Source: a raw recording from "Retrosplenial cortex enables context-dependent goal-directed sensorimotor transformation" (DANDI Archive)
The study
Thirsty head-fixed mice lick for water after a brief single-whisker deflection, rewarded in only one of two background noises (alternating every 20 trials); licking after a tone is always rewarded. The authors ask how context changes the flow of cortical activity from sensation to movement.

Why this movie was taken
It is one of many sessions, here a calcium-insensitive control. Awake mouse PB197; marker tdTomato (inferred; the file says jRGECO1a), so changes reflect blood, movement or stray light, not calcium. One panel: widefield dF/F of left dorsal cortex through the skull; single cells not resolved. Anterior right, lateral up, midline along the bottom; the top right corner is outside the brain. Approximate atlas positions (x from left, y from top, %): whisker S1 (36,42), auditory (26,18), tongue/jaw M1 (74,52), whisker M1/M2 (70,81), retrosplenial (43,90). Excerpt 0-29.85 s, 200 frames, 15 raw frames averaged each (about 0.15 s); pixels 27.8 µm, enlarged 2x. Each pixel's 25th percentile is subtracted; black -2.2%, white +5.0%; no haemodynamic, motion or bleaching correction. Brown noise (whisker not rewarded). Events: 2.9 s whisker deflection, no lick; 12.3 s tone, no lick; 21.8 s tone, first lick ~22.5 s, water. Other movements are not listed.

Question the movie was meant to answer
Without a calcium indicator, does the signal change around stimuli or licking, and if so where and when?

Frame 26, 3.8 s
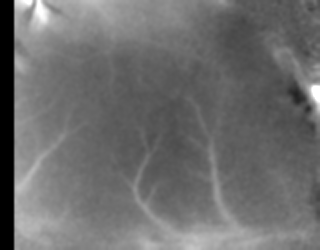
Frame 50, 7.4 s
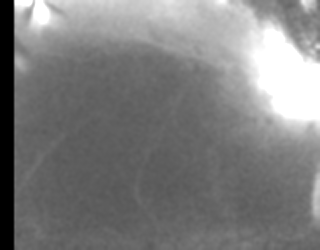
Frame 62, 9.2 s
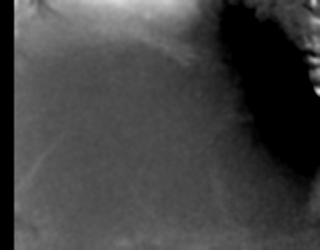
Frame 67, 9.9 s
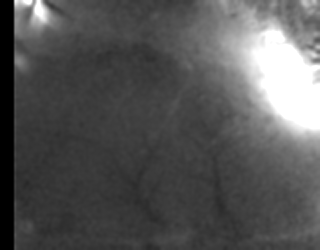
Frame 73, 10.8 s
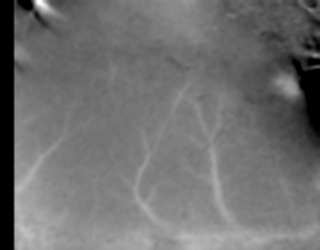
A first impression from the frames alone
Two different shadows appear, and the licking-type shadow also occurs without listed licks. Seen: a diagonal frontal shadow with a small bright triangle at the anterior edge appears at 9.2-9.3, 22.1-23.9 and 29.6-29.9 s. The posterior vein is the first or brightest vein at 9.3, 22.1 and 29.9 s. A smoother shadow that also covers the lateral margin appears at 1.7 and 25.2 s, with all three veins bright. The first type spans licking and begins about 0.4 s before the first listed lick. Inference: it may be one recurring facial or forelimb action, including mouthing or licks that miss the spout, which pairs posterior-medial brightening with false frontal suppression. The second type may be a raised limb. The notes treated shadow as one phenomenon.

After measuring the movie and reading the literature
Jaw-like shadow precedes licks in calcium-blind control mice
In three mice whose brain glow cannot report nerve activity, a shadow at the front edge of the picture came before all seven recorded first licks, and at other times too, so it probably shows the face or jaw moving and not brain activity.

This mouse carries a marker that does not report calcium, yet the front of the picture darkens abruptly several times. The first reader proposed two kinds of shadow and a recurring face or limb action that also occurs without listed licks.

No face video, raw image or histology could be examined, so the movement itself is not identified.

The anterior shadow is real. The anterior rim falls to the display floor at 9.15-9.6, 22.05-24.0 and 29.55-29.85 s while the lateral rim stays bright, and the posterior vein then has the most contrast. Brief copies at 3.45 and 6.45 s were missed. The bright triangle is merely an uncovered part of an edge that is bright in quiet frames. The wider shadow exists, but two separate kinds are not established: clustering is weak and one lick bout in another session passes from one pattern to the other. Nothing supports a raised limb specifically.

In four control movies from three mice, 7 of 7 first licks are preceded by the shadow, 0.1-0.25 s after the stimulus and 0.25-0.8 s before spout contact; chance alignment gives 0.69. This holds over a range of thresholds, falling to 6 of 7 at the strictest. The shadow is deeper in lick than in no-lick trials, but it is not confined to licks: 4 of 9 no-lick trials show a drop above 2.5% within 0.6 s, two of them during laser trials. This supports the reader's view that it occurs without listed licks; mouthing, failed licks and startle cannot be told apart.

The paper reports jaw opening about 103 ms after a rewarded whisker stimulus. I therefore favour an orofacial movement, probably jaw opening. The shadow fades smoothly into the brain over about a millimetre. Tongue-jaw and anterolateral motor cortex fall in 7 of 7 lick-linked steps; retrosplenial cortex rises in 5 of 7 and is flat in 2. So false frontal suppression is consistent, while posterior-medial brightening is common but loosely coupled to the rim.

The one calcium-indicator movie shows a flat rim at one lick; at the other a cortical rise could hide it. The controls are PV-Cre x tdTomato, so labelled jaw muscle is possible, but this is untested. Subtraction, clipping and frame averaging affect depth and timing precision and cannot create lick-timed steps.

The nearest opened paper already says that licking and chewing move the brain. What remains new is the lick-preceding rim shadow and its halo over frontal cortex. The source plots averaged controls in Figure 3-figure supplement 1, not viewable here, and describes no such shadow in the passages read.

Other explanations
1. Blink, eye or eyelid movement at the anterolateral margin: fits place and speed; a 2 s shadow through licking is long for a blink. About 12%; not separable without video.
2. Startle, or laser-evoked movement in rec_16214346 trials: fits two of the no-lick events; does not explain larger drops in lick trials. May add to some events.
3. Raised forelimb or opaque object: expects an edge, and should also occur in jRGECO1a mice; a smooth halo is seen, but only one jRGECO1a movie. About 8% for the anterior pattern, 20% for the lateral one. No positive evidence for the reader's 'raised limb'.
4. Brain or skull displacement, tilt or defocus by jaw force: likely adds the posterior-medial and vein brightening (licking and chewing move the brain). As sole cause of the rim shadow about 20%. Not tested: no registration, as dF/F hides anatomy.
5. Haemodynamics: 0.15-0.3 s on and off steps rule out neurovascular flow for the steps; fast mechanical venous changes remain possible for veins. Under 5% for the shadow.
6. Processing: percentile subtraction sets the zero, clipping flattens depth, 0.15 s averaging (0.1 s in one movie) blurs onset; none creates steps timed to licks.
7. Neuronal suppression: excluded if the inferred tdTomato line is right.

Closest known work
Nearest: PMC12119086 (opened at passages). GFP mice; names chewing and licking, via masseter, among the strongest drivers of brain movement and measures non-calcium signals. Same: lick-related non-neural signal. Left as new: an off-brain rim shadow preceding 7 of 7 first licks, with a negative halo over tjM1 and ALM.
PMC8285666 (opened at passages): lick task with tdTomato controls; positive intrinsic signals in midline and frontal regions. Same: control signal in such a task. Differs: treated as haemodynamic; no rim shadow in the passages seen.
PMC13313688 (source, opened): tdTomato averages; rim not described in passages read.
PMC6953699 (not opened; abstract): temporalis movement corrupts human fNIRS. Same idea, different preparation.
PMC3441610 (not opened; abstract): parvalbumin in fast-twitch muscle; bears only on mechanism.

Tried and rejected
Bright triangle as a marker: rejected. Two discrete classes: not upheld. '0 of 5 no-lick stimuli followed by shadow': withdrawn after counting all 9 no-lick trials and using a detector-free measure. The first detector gave drift or unclear events (main 10.8 s, rec_16214334 24.6 s, jRGECO1a frame 87) and missed frame 24; total onsets range from 10 to 32 with threshold, so counts of unlisted events are approximate. One rerun was needed after a script error. Searches found no direct demonstration of PV-Cre reporter in jaw muscle. Mean rim-versus-posterior correlations over whole movies are weak and change sign (main -0.52, others -0.28 to +0.29 for tdTomato), and frame-to-frame ones are only -0.09 to -0.32, so posterior brightening is not tightly coupled to the rim.

